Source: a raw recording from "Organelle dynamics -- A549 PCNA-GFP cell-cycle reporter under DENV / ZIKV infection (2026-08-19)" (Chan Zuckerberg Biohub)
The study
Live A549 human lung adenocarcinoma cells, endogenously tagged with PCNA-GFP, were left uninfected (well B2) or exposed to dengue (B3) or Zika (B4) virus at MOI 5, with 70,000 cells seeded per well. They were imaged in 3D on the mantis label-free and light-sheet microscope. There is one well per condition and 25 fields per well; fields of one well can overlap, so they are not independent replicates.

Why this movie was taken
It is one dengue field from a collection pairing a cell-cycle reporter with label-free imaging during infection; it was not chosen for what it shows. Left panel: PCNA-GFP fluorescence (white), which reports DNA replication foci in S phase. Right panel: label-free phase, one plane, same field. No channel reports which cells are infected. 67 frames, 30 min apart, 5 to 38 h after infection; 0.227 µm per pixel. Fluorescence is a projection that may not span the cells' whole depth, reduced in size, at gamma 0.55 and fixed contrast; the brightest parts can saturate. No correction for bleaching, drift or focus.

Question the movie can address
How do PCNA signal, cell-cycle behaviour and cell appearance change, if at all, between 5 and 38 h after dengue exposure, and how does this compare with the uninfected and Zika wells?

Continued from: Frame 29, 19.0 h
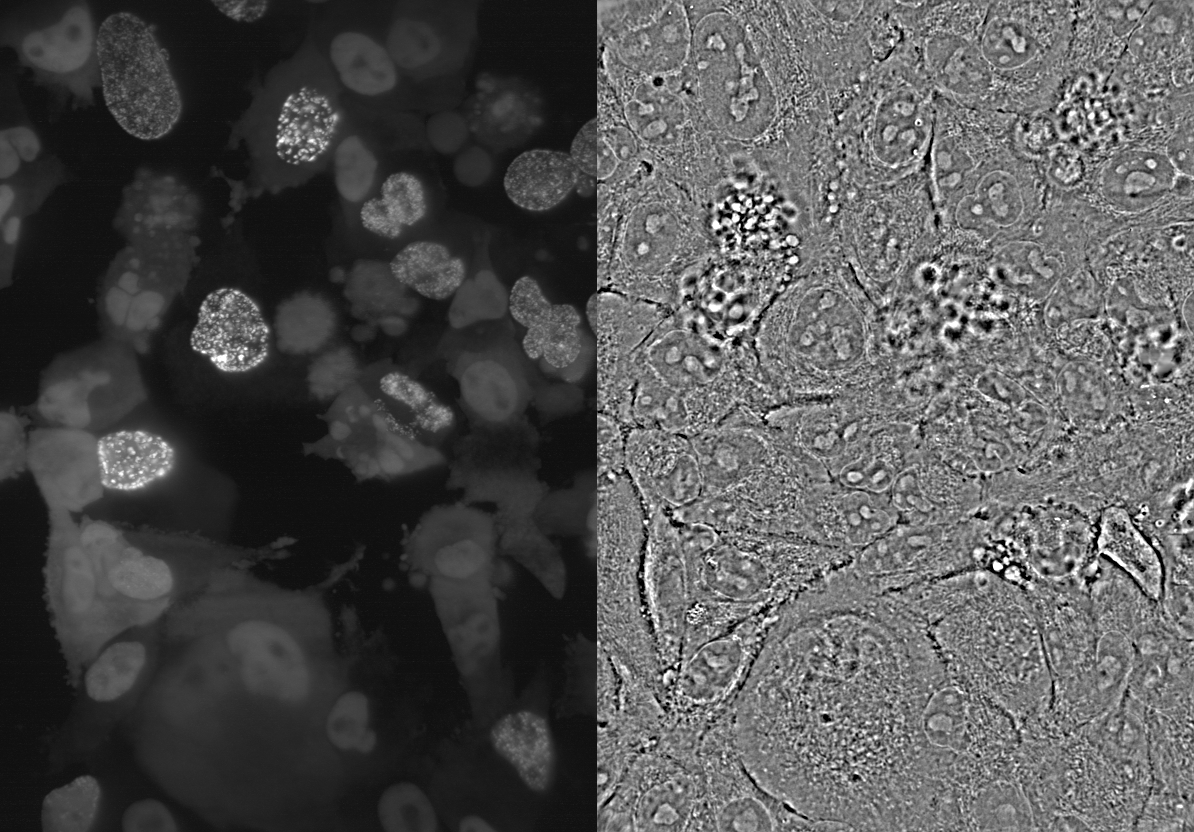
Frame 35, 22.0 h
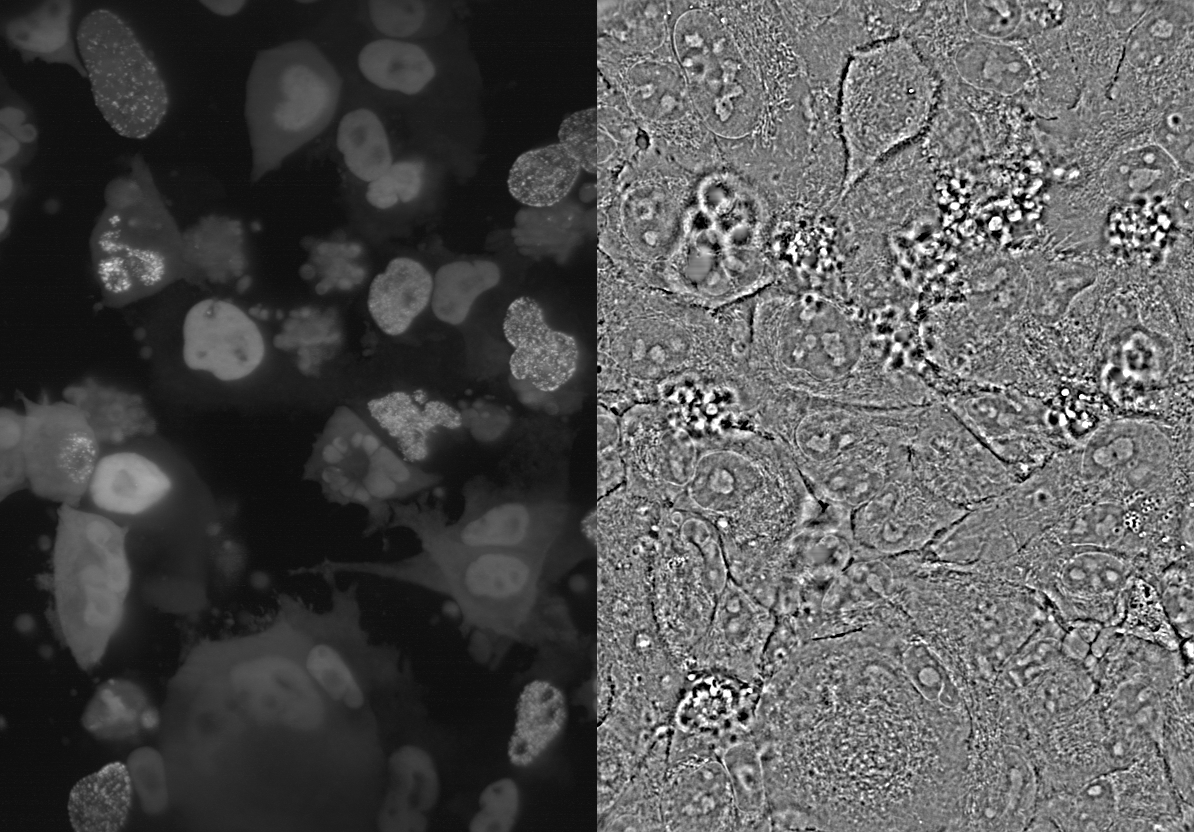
Cells continue to complete DNA synthesis, but further collapses begin from interphase. Three late-S nuclei unload PCNA abruptly. The upper one keeps a few foci at 19.5 h and is smooth by 20.0 h, the left one by 20.5 h, and the central one goes from large clusters at 20.0 h to sparse spots at 20.5 h and smooth at 21.0 h. None has clearly entered mitosis by 22.0 h, although the upper cell is retracting. For its nucleus that makes about 2 h, slightly beyond earlier G2s, but one cell cannot establish a delay.

Two lower-left cells shrink from intact nuclei into compact, vesicular remains around 20.5–21.0 h, probably apoptosis. One nucleus turned granular at 20.0 h, just before its apparent collapse.

At upper left, a multinucleate cell has survived among the remains of its two collapsed neighbours, which partly cover it in phase. Its several nuclei stay smooth to 21.5 h and all fill with intense foci by 22.0 h, down to the smallest body. That shared switch fits S-phase entry driven by one cytoplasm, although DNA repair could also gather PCNA. Dengue's role remains unresolved.

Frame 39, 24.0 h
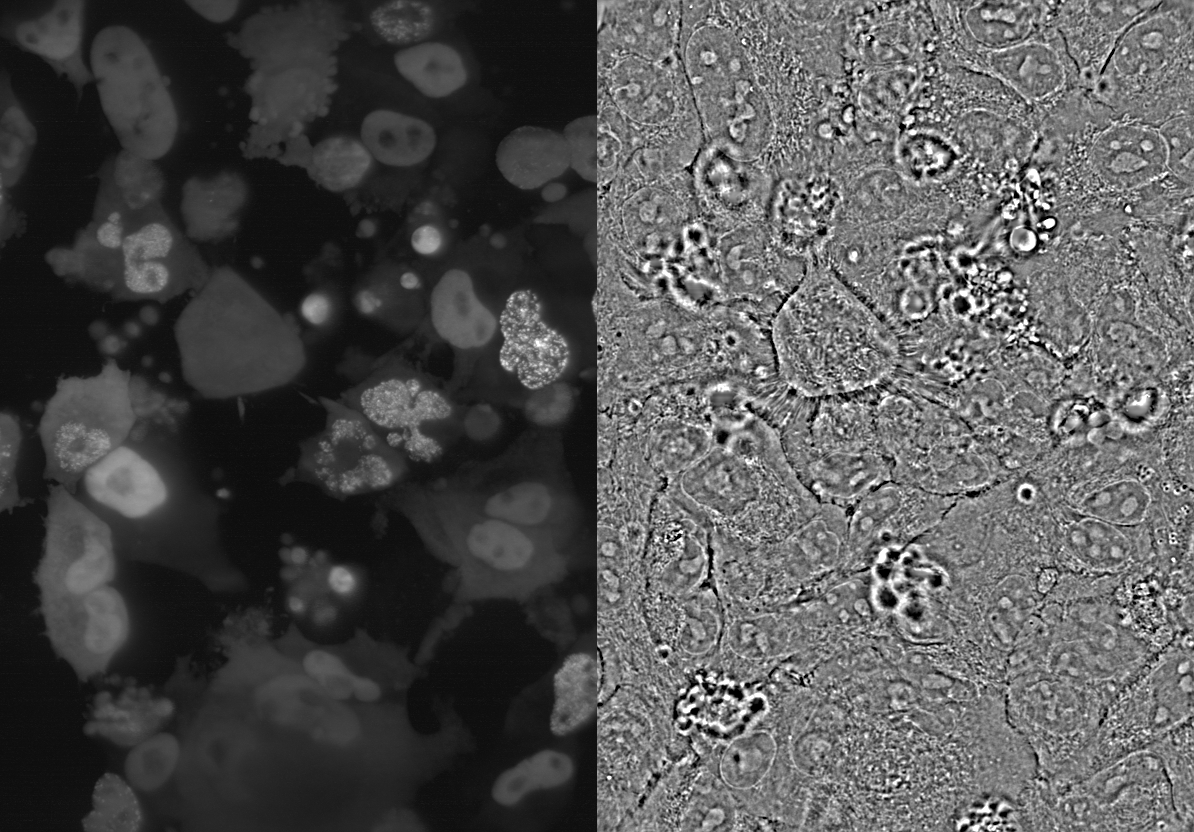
Cells in this dengue-exposed field still enter mitosis at 24 h, while others die from interphase. The upper cell, releasing PCNA at 22.0 h, is round by 22.5 h and a blebbed, dividing-looking pair by 23.0 h, so its mitosis was brisk. The large smooth nucleus left of centre stays intact to 23.5 h, then its PCNA fills an angular cell by 24.0 h as the envelope breaks down. This is the nucleus that still held sparse late-S spots at 20.5 h and was smooth by 21.0 h, so its G2 lasted about 2.5–3 h, longer than earlier ones but not arrest.

A smooth, multilobed cell near the centre gains a few foci at 22.5 h and many in every lobe by 24.0 h, as S-phase entry would produce. The upper-left multinucleate cell keeps foci in all its nuclei and stays spread, as expected for continuing replication. The elongated upper-left nucleus finishes S, its last clusters gone by 24.0 h.

Right of centre, a granular nucleus indents at 23.0 h and breaks into compact bodies by 23.5 h without rounding, probably apoptosis. Dengue's role remains untested.

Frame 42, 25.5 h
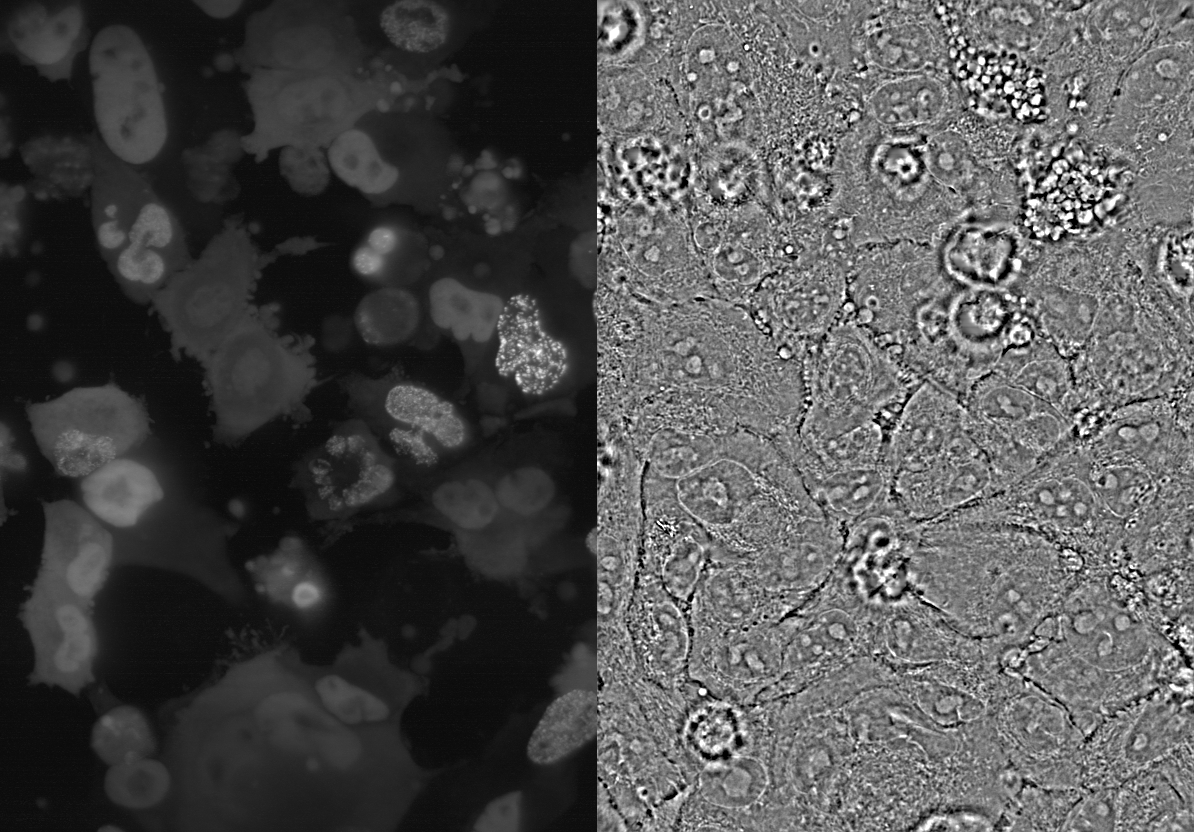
The large cell left of centre completes mitosis quickly. Its envelope had broken down by 24.0 h, when retraction fibres still anchored its angular outline. It is notched and blebbing by 24.5 h, two adjoining cells are present by 25.0 h, and by 25.5 h each has a faint nucleus reimporting PCNA. Its G2 of about 2.5–3 h therefore ended in an apparently successful division.

Replication continues at different stages. The bright nucleus near the right edge gathers PCNA into larger clusters, progressing toward late S. The lobed central nuclei keep fine foci, while the foci in the upper-left multinucleate cell weaken in all its nuclei together as the cell stays spread.

Two smooth nuclei at upper right collapse without preceding mitotic rounding, one by 24.5 h and the other by 25.5 h, leaving vesicular masses in phase, probably apoptosis. Nearby, scattered blebs give way to two rounded bodies with compact PCNA. One loses most of its bright bodies by 25.5 h, possibly late degradation, though recovery is not excluded. Dengue's role remains unknown.

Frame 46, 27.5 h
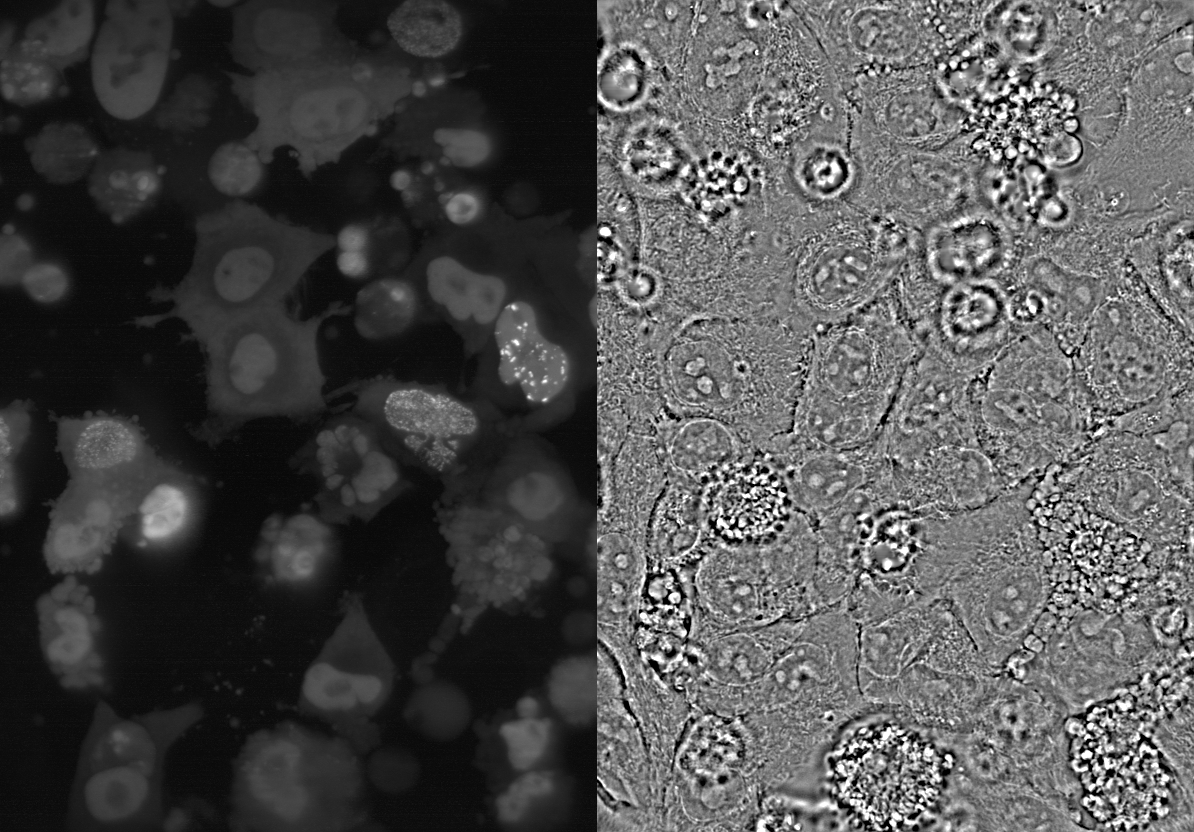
Death from interphase is now outpacing visible division: at least five cells collapse in 2 h without mitotic rounding. The bright smooth-nucleus cell at left becomes a vesicular mass by 26.0 h. The giant lower cell is still spread at 26.5 h but blebs at 27.0 h and is a compact ball by 27.5 h. The dim cell right of centre and the lower-left pair also bleb. Several remains retain PCNA, so their membranes have not fully ruptured, which favours apoptosis.

Cell-cycle stage does not protect them. The lower-right nucleus loses its foci by 26.5 h, then its cell collapses by 27.5 h. The upper-left multinucleate cell loses its foci after at least 3.5 h of apparent replication, without a coarse late-S pattern, and breaks up by 27.0 h; its replication may have been cut short rather than completed.

Survivors progress: the central ring-lobed nucleus clears its foci, the right-edge nucleus reaches isolated late-S clusters, and the new daughters concentrate PCNA in their nuclei. Delayed dengue cytopathology could explain the deaths, but phototoxicity or crowding could too.

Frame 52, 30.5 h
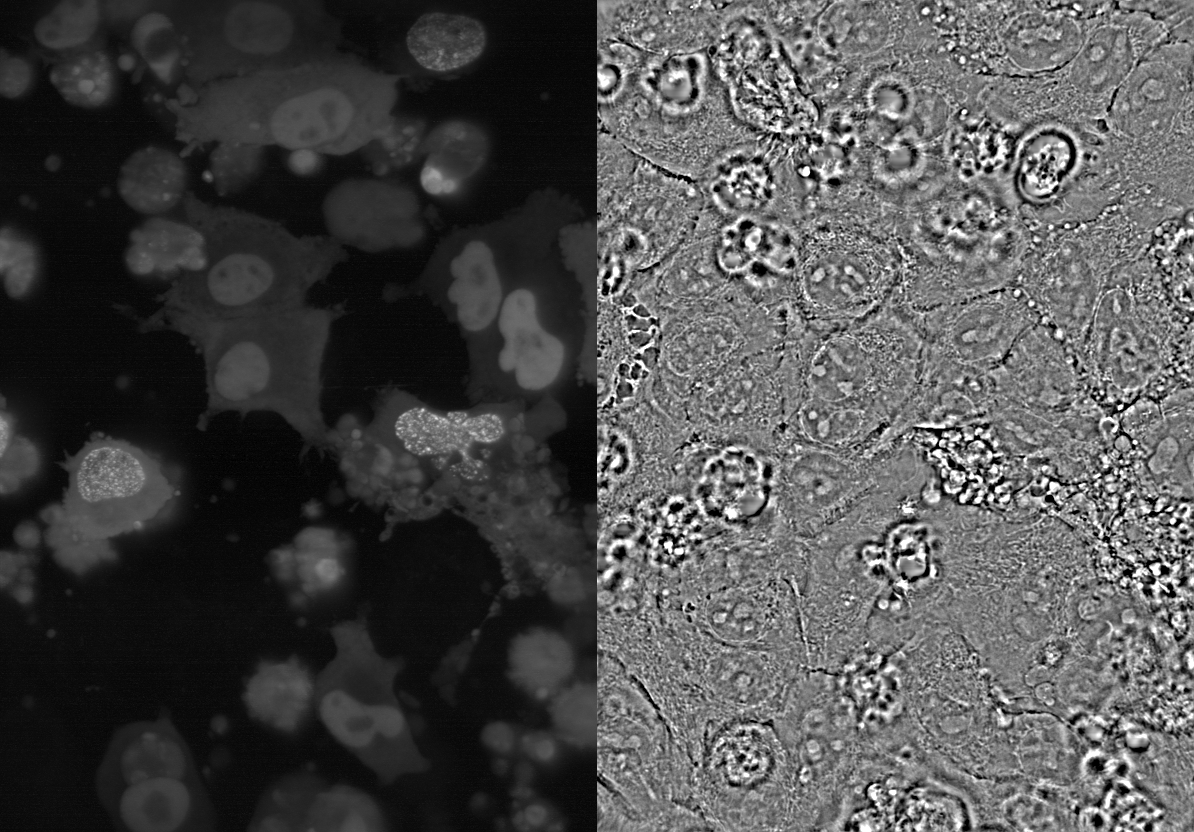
Replication, division and death now run side by side. The right-edge nucleus unloads its last late-S clusters by 28.0 h yet stays smooth and undivided at 30.5 h; at 2.5 h or more, its G2 exceeds the shortest earlier ones without showing arrest. The bright central S-phase nucleus gathers fine foci into coarser ones, and its small side bodies keep foci too, so they still load replication machinery.

The neighbouring ring-lobed cell, a survivor at 27.5 h, holds its shape until 30.0 h and is a vesicular mass by 30.5 h. The smooth upper-left cell collapses similarly by 28.5 h. At left, one cell sharpens its S-phase foci while its smooth-nucleus partner becomes blebbed by 30.0 h, and the adjacent bright remnant fragments and disappears, perhaps by lysis, detachment or engulfment. A different change begins at the left margin, where a still-spread cell shows a honeycomb of clear vacuoles by 30.5 h.

Cells with little PCNA signal still divide: phase shows a metaphase plate at 29.5 h, and flattening cells, probably its daughters, take its place by 30.0 h. Many such cells remain flat while PCNA-bright cells collapse, which makes GFP-linked phototoxicity worth testing alongside dengue.

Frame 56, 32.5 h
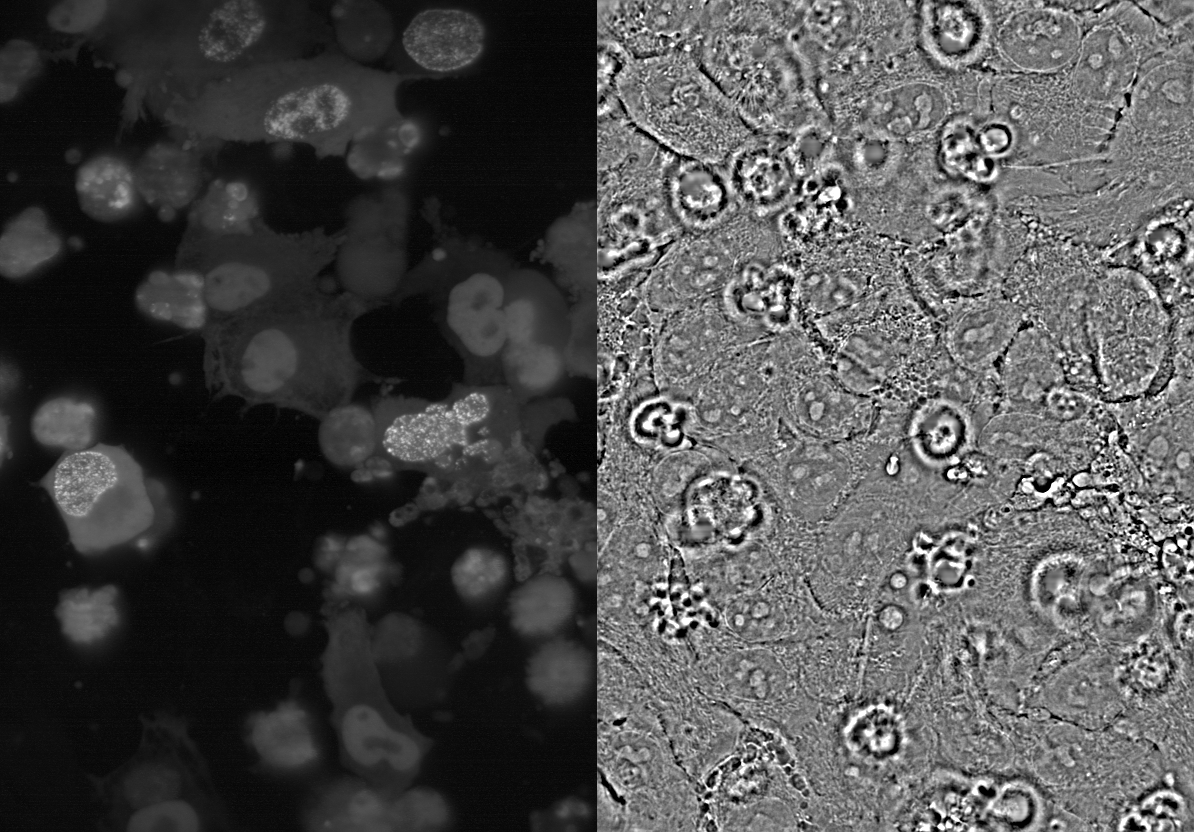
Surviving cells still start replication at 32.5 h, so origin firing is not blocked across the field. Two neighbouring nuclei near the top, smooth through 31.5 h, both hold many PCNA foci by 32.0 h and keep them at 32.5 h. They are the two daughters of the upper cell that divided at about 23 h, so both sisters spent about 9 h in G1 and entered S phase within the same 30 min. The upper-right and central S-phase nuclei keep their foci.

The left S-phase cell keeps fine foci while it becomes more compact, its spiky margin turns smoother and its nucleus indents. Bright PCNA fills its cytoplasm too, but the distinct nucleus argues against envelope breakdown. This may be cell stress during replication.

The right-edge G2 nucleus stays smooth to 32.0 h, at least 4 h after S phase, suggesting a longer delay than before. At 32.5 h its cell is rounding and the nucleus is less distinct; mitotic entry and early collapse both fit. The daughters from about 25 h remain smooth and spread, consistent with G1, while a lower-left cell fills with clear vacuoles by 32.5 h. Rounded remnants nearby retain PCNA and bright puncta, consistent with slow apoptotic breakdown. Dengue's role remains unresolved.

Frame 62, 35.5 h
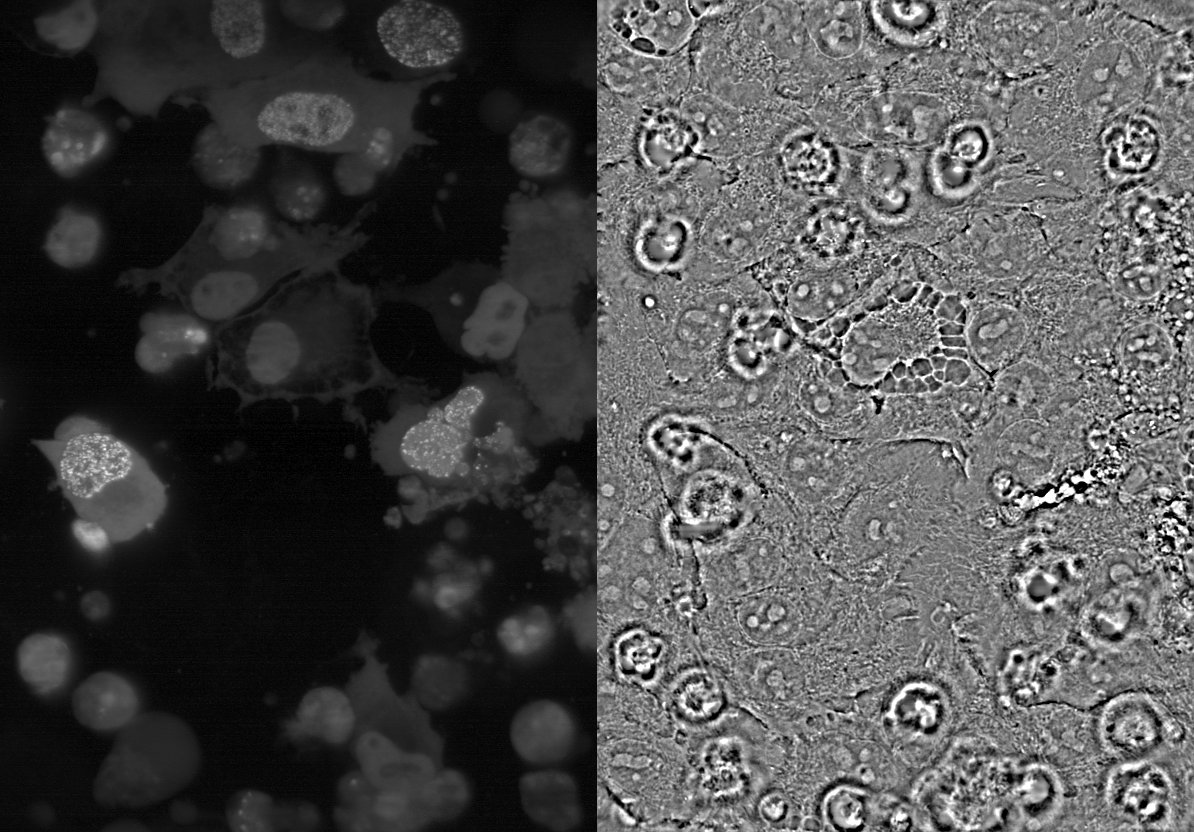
One of the two daughters from about 25 h is filling with vacuoles while its nucleus stays intact, a slower course than the abrupt collapses seen earlier. A patch of small vesicles is already packed beside the nucleus by 32.5–33.0 h, and the vesicles enlarge into a peripheral ring by 35.5 h. Cytoplasmic PCNA is excluded from them, so they are probably membrane-bound: swollen ER, endolysosomes or macropinosomes. Its partner is much less affected, while other spread cells at the left margin and lower left carry similar vacuoles and another at upper left joins them by about 34.5 h. Zika causes ER-derived vacuolation in other cells (PMC6971992), but dengue cannot be assigned here without an infection marker.

The right-edge cell was entering mitosis, not collapsing: it is round at 33.0 h, paired by 33.5 h and has spread as two cells by 35.5 h. Its G2 therefore lasted roughly 4.5 h, but did not end in arrest.

Replication continues in the two uppermost nuclei, the central cell and the left cell. The upper-right nucleus has coarser foci, consistent with S-phase progression.

